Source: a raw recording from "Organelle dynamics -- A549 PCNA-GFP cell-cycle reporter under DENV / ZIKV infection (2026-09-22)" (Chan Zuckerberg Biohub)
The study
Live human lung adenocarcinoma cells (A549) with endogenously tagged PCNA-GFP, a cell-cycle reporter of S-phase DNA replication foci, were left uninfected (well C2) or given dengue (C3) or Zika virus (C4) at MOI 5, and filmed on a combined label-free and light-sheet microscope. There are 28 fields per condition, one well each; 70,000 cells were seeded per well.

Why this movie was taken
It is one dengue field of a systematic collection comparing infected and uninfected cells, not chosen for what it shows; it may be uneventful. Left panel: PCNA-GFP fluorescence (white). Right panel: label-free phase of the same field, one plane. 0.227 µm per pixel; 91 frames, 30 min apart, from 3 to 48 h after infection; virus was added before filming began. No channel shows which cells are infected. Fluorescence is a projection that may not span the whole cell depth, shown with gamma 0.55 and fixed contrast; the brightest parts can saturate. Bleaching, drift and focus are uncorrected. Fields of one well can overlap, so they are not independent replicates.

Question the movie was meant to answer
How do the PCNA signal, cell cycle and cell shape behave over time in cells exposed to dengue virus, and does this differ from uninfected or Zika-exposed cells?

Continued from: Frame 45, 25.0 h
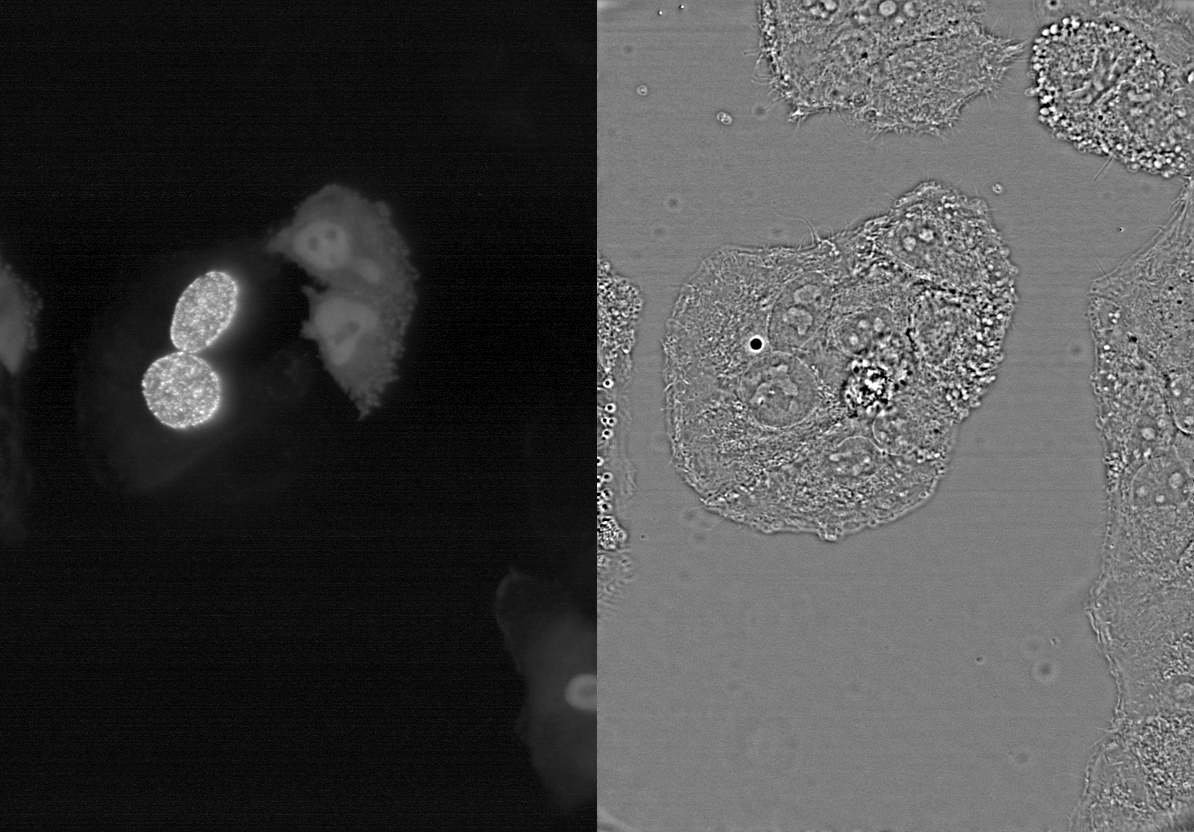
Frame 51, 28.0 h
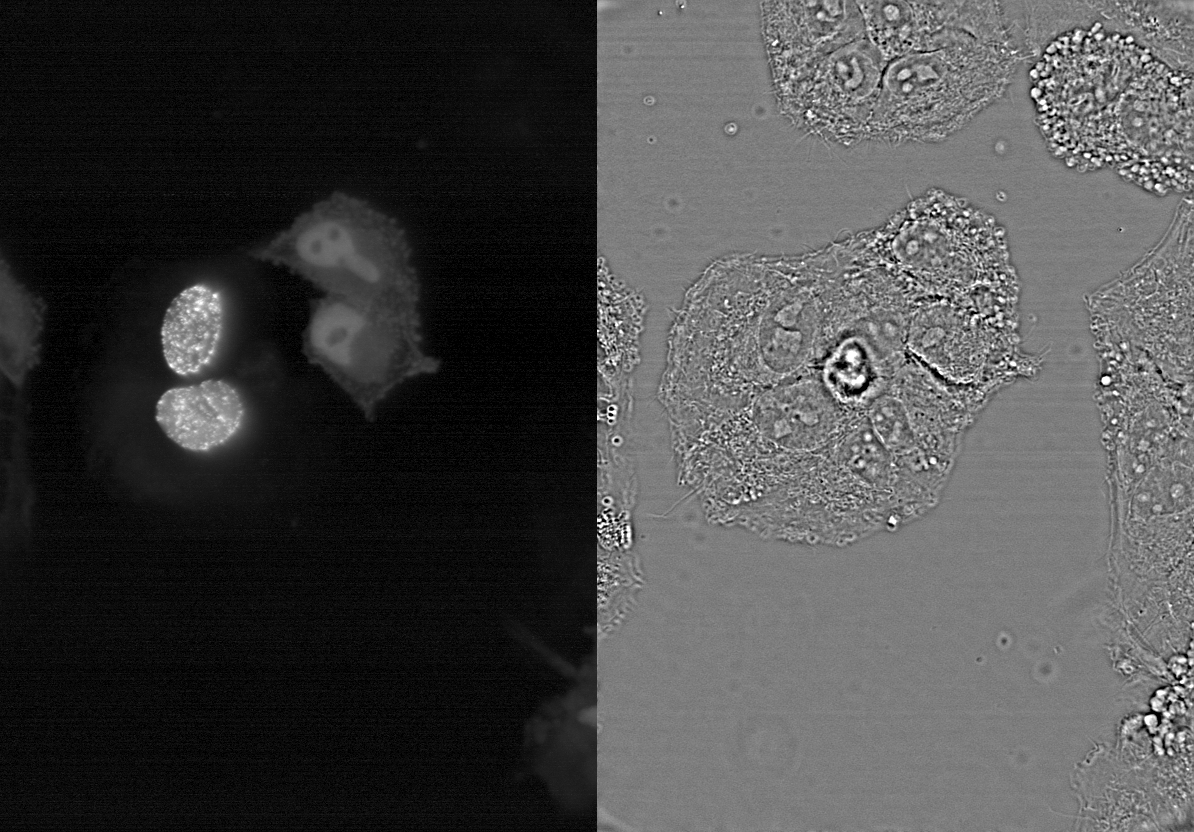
The two replicating neighbours are still copying DNA about 15 and 17 h after S onset. Their PCNA foci stay numerous, with some at the rim, and grow more contrasted, so late S is approaching without the sparse, large sites yet. This S phase is still within the 13 to 21 h seen in uninfected fields of this experiment. At 28 h the lower nucleus is flattened and notched on the side facing the apoptotic body, which now lies against the gap between the two nuclei, so the corpse is probably pressing on it. The dense inclusion shrinks to a point by 26 h, so it was being resorbed or was leaving the plane.

The dying cell condenses from a granular mass to a compact, smooth-edged body by 26.5 h and produces no daughters, which supports apoptosis. Its neighbours remain intact and may extrude or engulf it.

The upper-island cell that rounded at 24.5 h is replaced by two nuclei with a boundary between them by 27 h, confirming a division more than a day after virus was added.

The G1 pair gains nuclear PCNA contrast but no foci about 15 h after cleavage. The lower daughter protrudes outward by 28 h.

At the far margin, one of the G1 daughters born at 15.5 h abruptly retracts into coarse blebs at 28 h. Only 12 h after birth and without any S phase seen, it is more likely dying than dividing.

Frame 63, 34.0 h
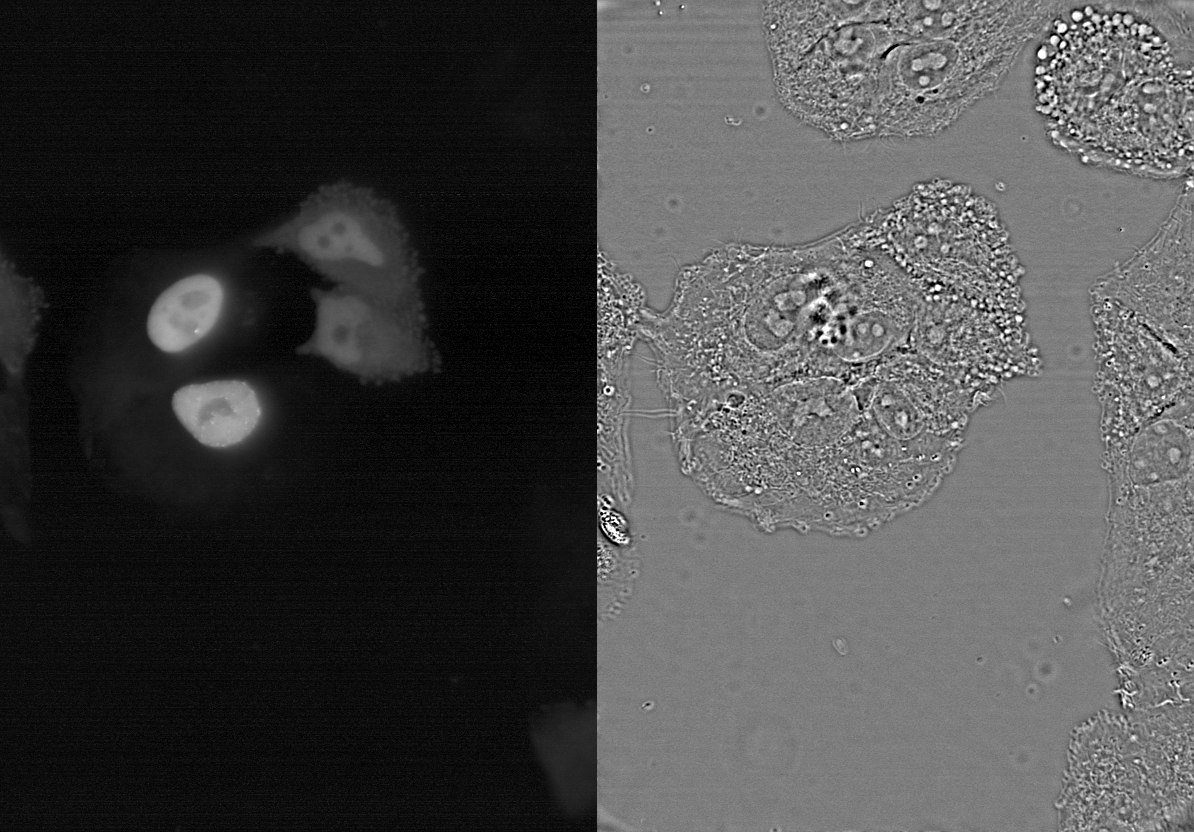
The upper of the two neighbours completes S phase after about 18.5 h, and the lower ends the bulk of its own after about 19 h. The upper nucleus gathers PCNA into large, sparse late-S foci at 29.5 to 30.5 h, keeps a few at 31 h and is smooth by 32 h except for one bright point. The lower loses most foci between 29.5 and 30 h, but tiny points remain, so residual replication or repair may persist. PCNA has otherwise unloaded into the nucleoplasm. Uninfected cells here take 13 to 21 h in S, so neither was blocked. Neither has divided by 34 h.

Clear vacuoles crowd the lower nucleus from 29 h, peak at 30 to 31 h and are mostly gone by 32.5 h; clear rims surround the G1 daughters' nuclei until about 31.5 h. Reversible ER or endosomal swelling is possible, from dengue or other stress.

The G1 pair remains focus-free 21 h after cleavage but diverges: nuclear PCNA stays strong relative to cytoplasm in the upper daughter and weakens in the lower. Falling nuclear PCNA accompanies cell-cycle exit in other cells (PMC5464964), so the lower may be turning quiescent.

The apoptotic body breaks into granules and moves against the upper nucleus by 30 h, perhaps engulfed. The collapsed margin daughter stays compact for hours without daughters, supporting death.

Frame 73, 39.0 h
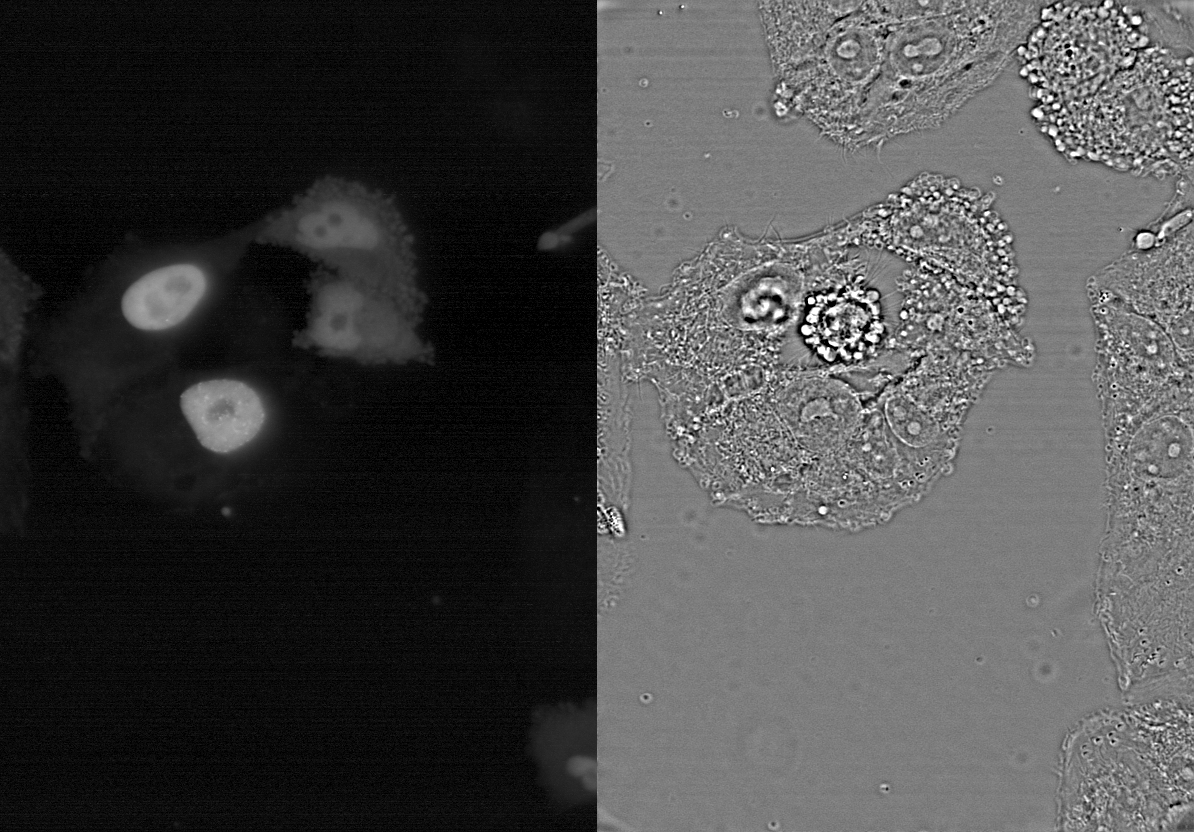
One of the surviving dim cells abruptly loses its grip on the island between 38.5 and 39 h. It contracts into a compact body ringed by coarse blebs, leaving gaps and fine retraction fibres against its neighbours. The form resembles the earlier apoptotic onset, but about 22 to 25 h after its birth mitosis is also plausible; only daughters or condensation will decide. The older apoptotic remains now overlie the upper PCNA-bright nucleus, probably inside or on top of that neighbour.

The two long-S cells still have not divided. The upper nucleus loses its last conspicuous point by about 37 h and stays smooth, some 7 h into an apparent G2. Uninfected cells in this experiment took about 1.5 to 10 h between losing their foci and dividing, so this delay is not yet abnormal. The lower keeps scattered tiny foci through 39 h, which fits residual replication or repair, and dengue need not be the cause.

The G1 pair remains focus-free and blebbed about 26 h after cleavage, strengthening prolonged G1 or quiescence. An uninfected pair in this experiment also stayed focus-free for some 40 h, so this is not peculiar to exposed cells.

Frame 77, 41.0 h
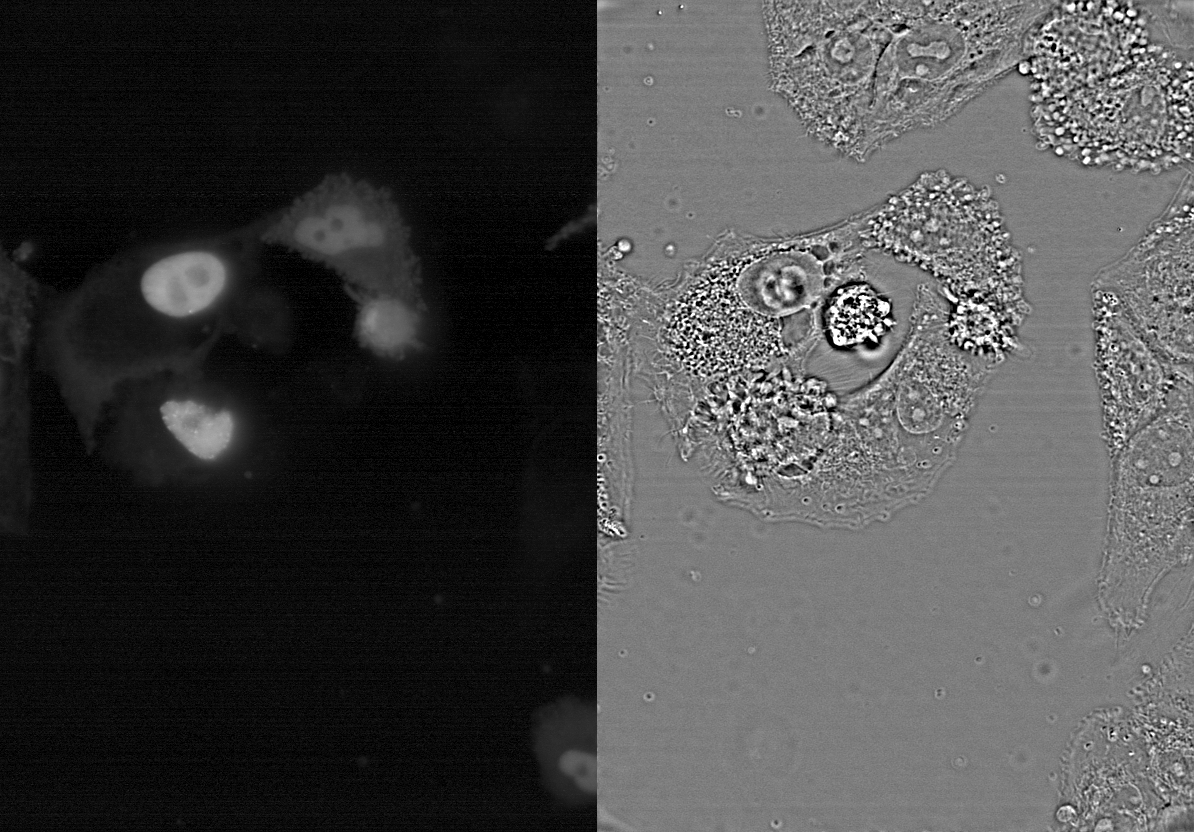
The island's cells begin failing in quick succession. The dim cell that contracted by 39 h condenses to a compact body without daughters, which favours apoptosis over mitosis. The lower G1 daughter stays spread until 40 h, then collapses by 40.5 h into a small blebbing ball on retraction fibres. It showed no S-phase foci after its birth, so this is probably death rather than division.

The lower long-S cell follows between 40.5 and 41 h: coarse blebs erupt around a shrunken, notched nucleus that still holds PCNA foci, its outline falling from about 245 to 160 µm² in half an hour. The retained foci and abrupt shrinkage suggest it is dying with replication or repair unfinished, although early mitosis is not yet excluded.

The upper cell keeps a smooth, G2-like nucleus, but its cytoplasm fills with coarse granules or vacuoles from about 39.5 h, beside the newly contracted dim cell, and PCNA is excluded there, probably by organelle swelling or crowding. Such clustering could fit late dengue cytotoxicity, but shared imaging stress or signals from dying neighbours could also explain it.

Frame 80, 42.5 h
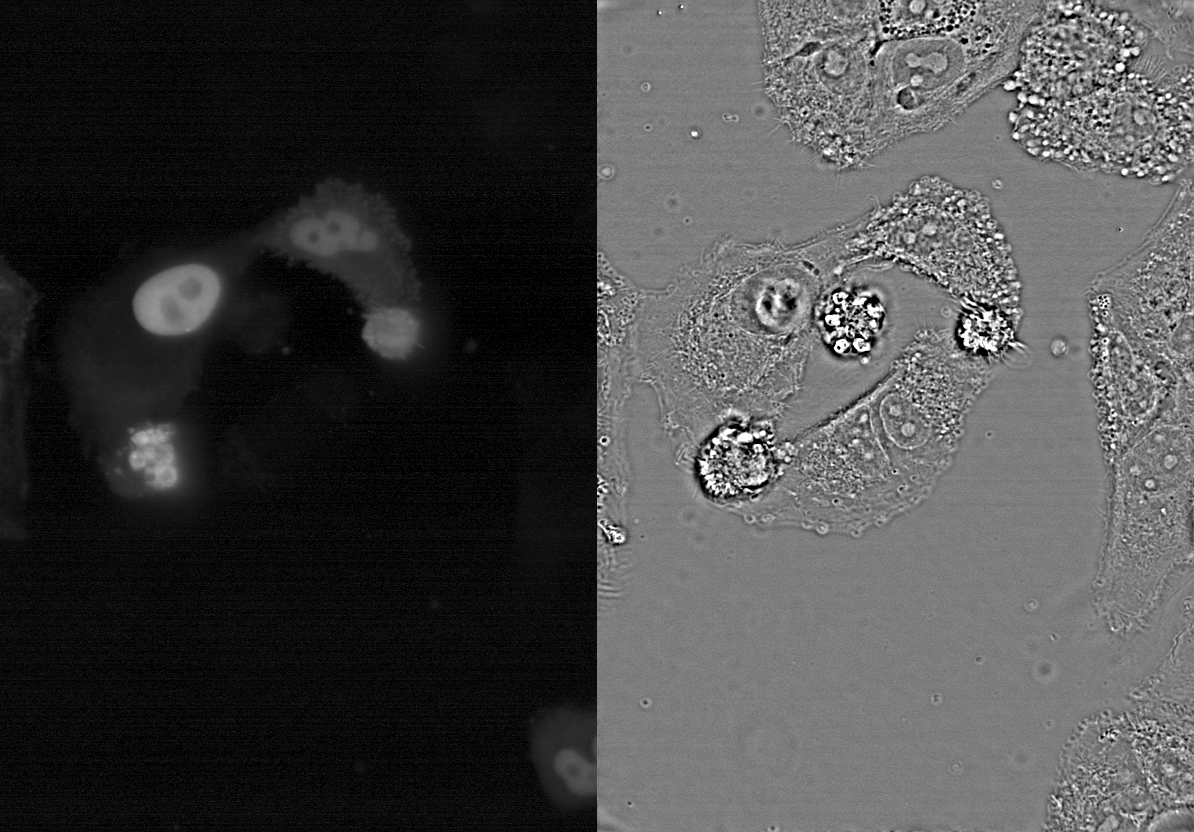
The lower long-S cell dies by apoptosis, which settles the question left open at 41 h. Its nucleus shrinks and buds by 41.5 h, breaks into a scattered cluster of PCNA-rich bodies by 42 h, and is packed into a rounded remnant by 42.5 h. In the earlier mitosis PCNA filled the whole cell; here it stays mostly in the nuclear pieces, as expected if caspases dismantle lamina and chromatin. Unfinished replication may have contributed, but the trigger is unknown.

The collapsed G1 daughter remains a small, spiky ball with no distinct nucleus and no daughters, supporting death. The dim cell's remnant coarsens into vesicles, while the two surviving dim cells stay spread.

The upper long-S cell instead recovers: its cytoplasmic granules, still dense at 42 h, largely clear by 42.5 h and PCNA evens out again, while its nucleus stays smooth and undivided, so that swelling or crowding was not a commitment to death. Clear vacuoles now crowd a cell in the upper island, so stress may not be confined to this island. Uninfected cells in this experiment also carry clusters of clear or dense vacuoles, so these alone do not point to dengue.

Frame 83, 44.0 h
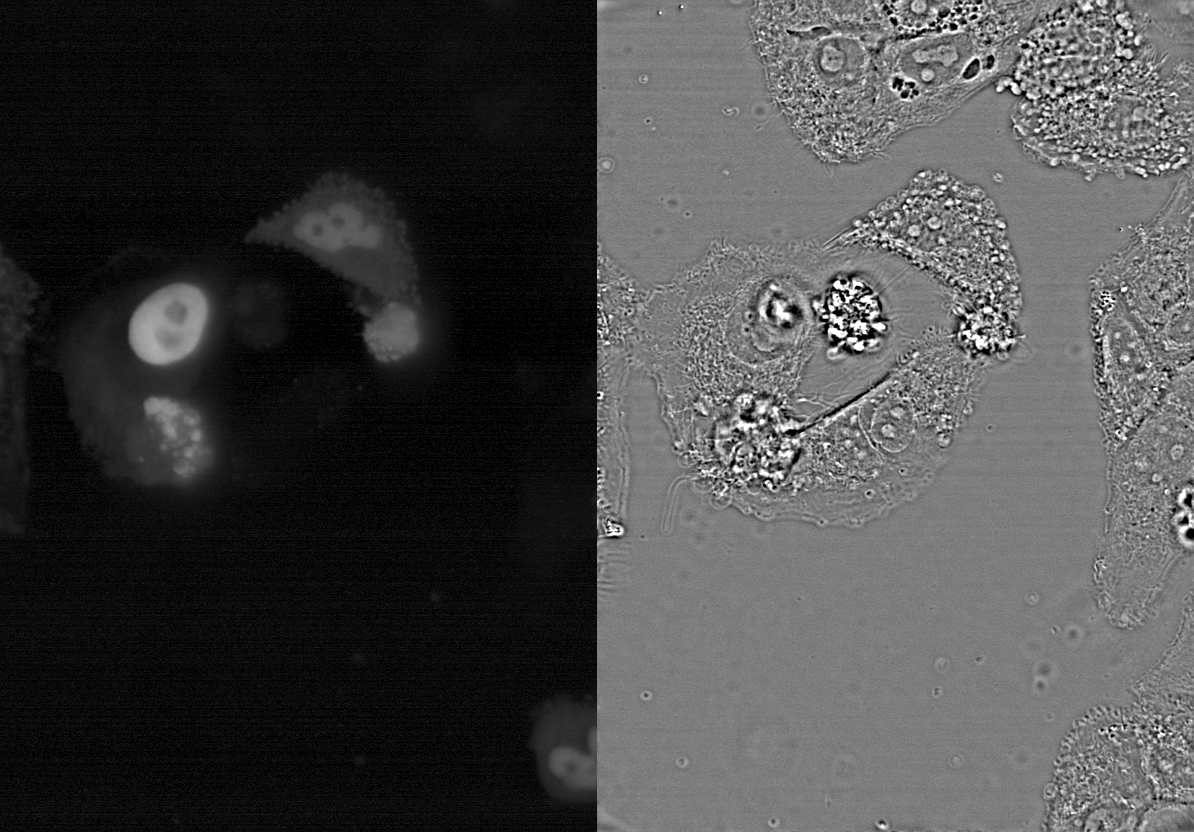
The dead long-S cell moves from compact corpse to dispersed remains. Its PCNA-rich nuclear bodies, clustered and some ring-like at 42.5 h, scatter into smaller, dimmer pieces by 43.5 h as the rounded remnant flattens into irregular lumps. Apoptotic disassembly is continuing, and the intact upper neighbour may be engulfing pieces, since its PCNA-containing cytoplasm reaches the remains; overlap in the projection could look the same. The collapsed G1 daughter also loses its spikes but keeps PCNA, so it has not visibly emptied its contents.

The upper neighbour stays spread with a smooth nucleus, undivided about 12 h after its S-phase foci cleared. That is now longer than the 1.5 to 10 h uninfected cells in this experiment took from their last foci to division, which strengthens a prolonged G2 or exit from the cycle. Between 43.5 and 44 h the surviving G1 daughter pulls back the arm joining it to this cell, probably as adhesion weakens under cortical tension. Its blebbed margin and lobed, focus-free nucleus persist; the lobes could reflect mechanical deformation or an imperfect division, and lobed nuclei also follow divisions in uninfected fields. Dengue remains one possible stress among several.

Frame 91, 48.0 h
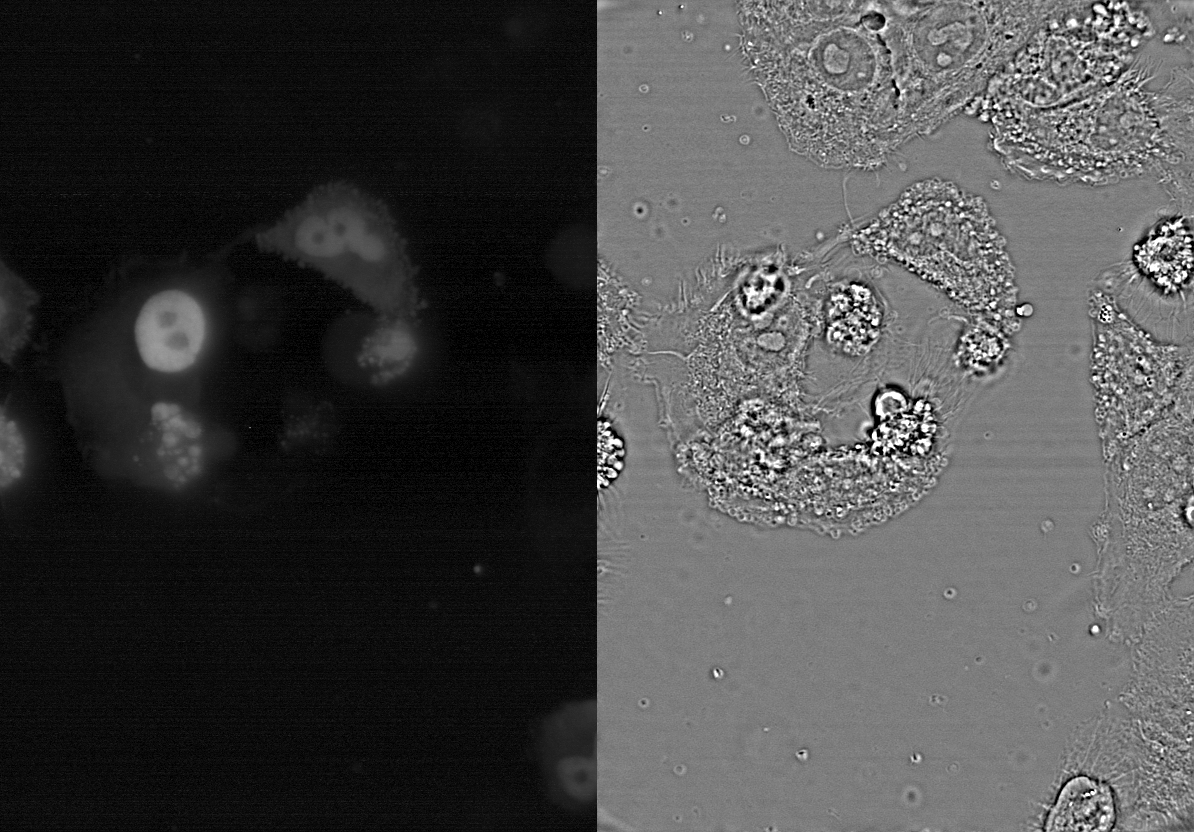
Cell death spreads while the earlier corpses swell. Between 45 and 45.5 h the collapsed G1 daughter puts out a smooth balloon filled with dim, diffuse PCNA as its body turns granular. The dim cell's remnant grows a clear balloon at 46 h, and the fragmented long-S cell a smaller one by 46.5 h. This fits early secondary necrosis, with fluid and soluble protein entering membrane that has lost its cortical support but still holds protein in.

One of the two surviving dim cells stays spread until 46.5 h, then by 47.5 h is a blebbed, vesicular body, probably apoptotic. At the far margins one cell contracts by 45.5 h into a granular ball without visible daughters, and another becomes a PCNA-granular ball by 47 h. A third retracts onto fibres by 47 h, with mitosis still possible.

The upper long-S cell remains smooth and undivided about 16 h after S, and the remains over its nucleus shift aside. The surviving G1 daughter is still focus-free about 34 h after birth, and regains a thin link to that cell. The upper island's vacuoles largely clear. Uninfected fields of this experiment fill with cells and show few corpses, so the late deaths fit dengue cytotoxicity; focus-free G1 is common to both. Which cells are infected remains unknown.

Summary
PCNA clamps polymerase to DNA, so it gathers into foci during S phase and is diffuse in G1 and G2. Early on, these cells cycle. One cell completes S phase by about 11 h and divides at 12.5 to 13.5 h, two neighbours enter S at about 11 and 13 h, both dim cells divide at 13.5 to 16 h, a margin S-phase cell divides at 15 to 16 h, and an upper-island cell still divides at about 24.5 h. The two neighbours clear most foci at 30 and 31.5 h. The upper then remains undivided, while the lower keeps tiny foci until it dies. The two central G1 daughters never show foci.

One dim cell probably dies at 24 h and a margin G1 daughter at 28 h. Deaths cluster later: another dim cell at 38.5 to 41 h, the lower G1 daughter from 40.5 h, the lower long-S cell at 40.5 to 42.5 h and probably another dim cell by 47.5 h. By 48 h the upper long-S cell and one G1 daughter survive among remains, while the upper island stays spread.

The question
This movie answers the question partly. It shows S phase and division early (3 to 16 h), S phases of about 19 h (11 to 31.5 h), an undivided G2-like state and focus-free daughters (31.5 to 48 h), and clustered shrinkage, blebbing and nuclear fragmentation (38 to 48 h). Blebbing alone is not death, since the first cell blebbed at 3 h, then spread and divided.

Three uninfected fields of the experiment temper this. Six S phases there lasted about 13 to 21 h, and one sister pair stayed focus-free for some 40 h, so neither long S nor long G1 marks exposure. What differs is the late death and the 16 h without division after S, against about 1.5 to 10 h in uninfected cells. A second dengue field and one Zika field also show many late corpses. These are few fields, one well per condition, with denser control fields and unmarked infection, so dengue is a plausible cause, not a demonstrated one.

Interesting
1. Two adjacent, possibly sister cells spend about 19 h in S, then diverge: one dies with foci, while the other stays smooth and undivided for 16 h. In a second dengue field, another cell cleared its foci at 18.5 h and fragmented at 25.5 h without dividing. Exposed cells may finish S but fail to enter mitosis. I am confident in the timing, but not in the cause. Track many cells across all wells, staining for γH2AX, cyclin B1, p21 and dengue NS3 or dsRNA.

2. Both daughters of the 13 h division stay focus-free, one for 34 h, with nuclear PCNA weakening in the one that dies. Falling PCNA accompanies quiescence in other cells (PMC5464964), but uninfected sisters also pause this long, so the pause is probably ordinary. I am moderately sure, as faint PCNA could hide weak foci. Test with a CDK2 reporter, p21 and EdU, including low-light controls.

3. The upper long-S cell fills with cytoplasmic granules from 39.5 h, clears them between 42 and 42.5 h and survives. This may be reversible organelle swelling, from virus or dying neighbours. I am sure of the reversal but not of its identity. Test with live ER, lysosome and lipid-droplet markers, then viral staining.

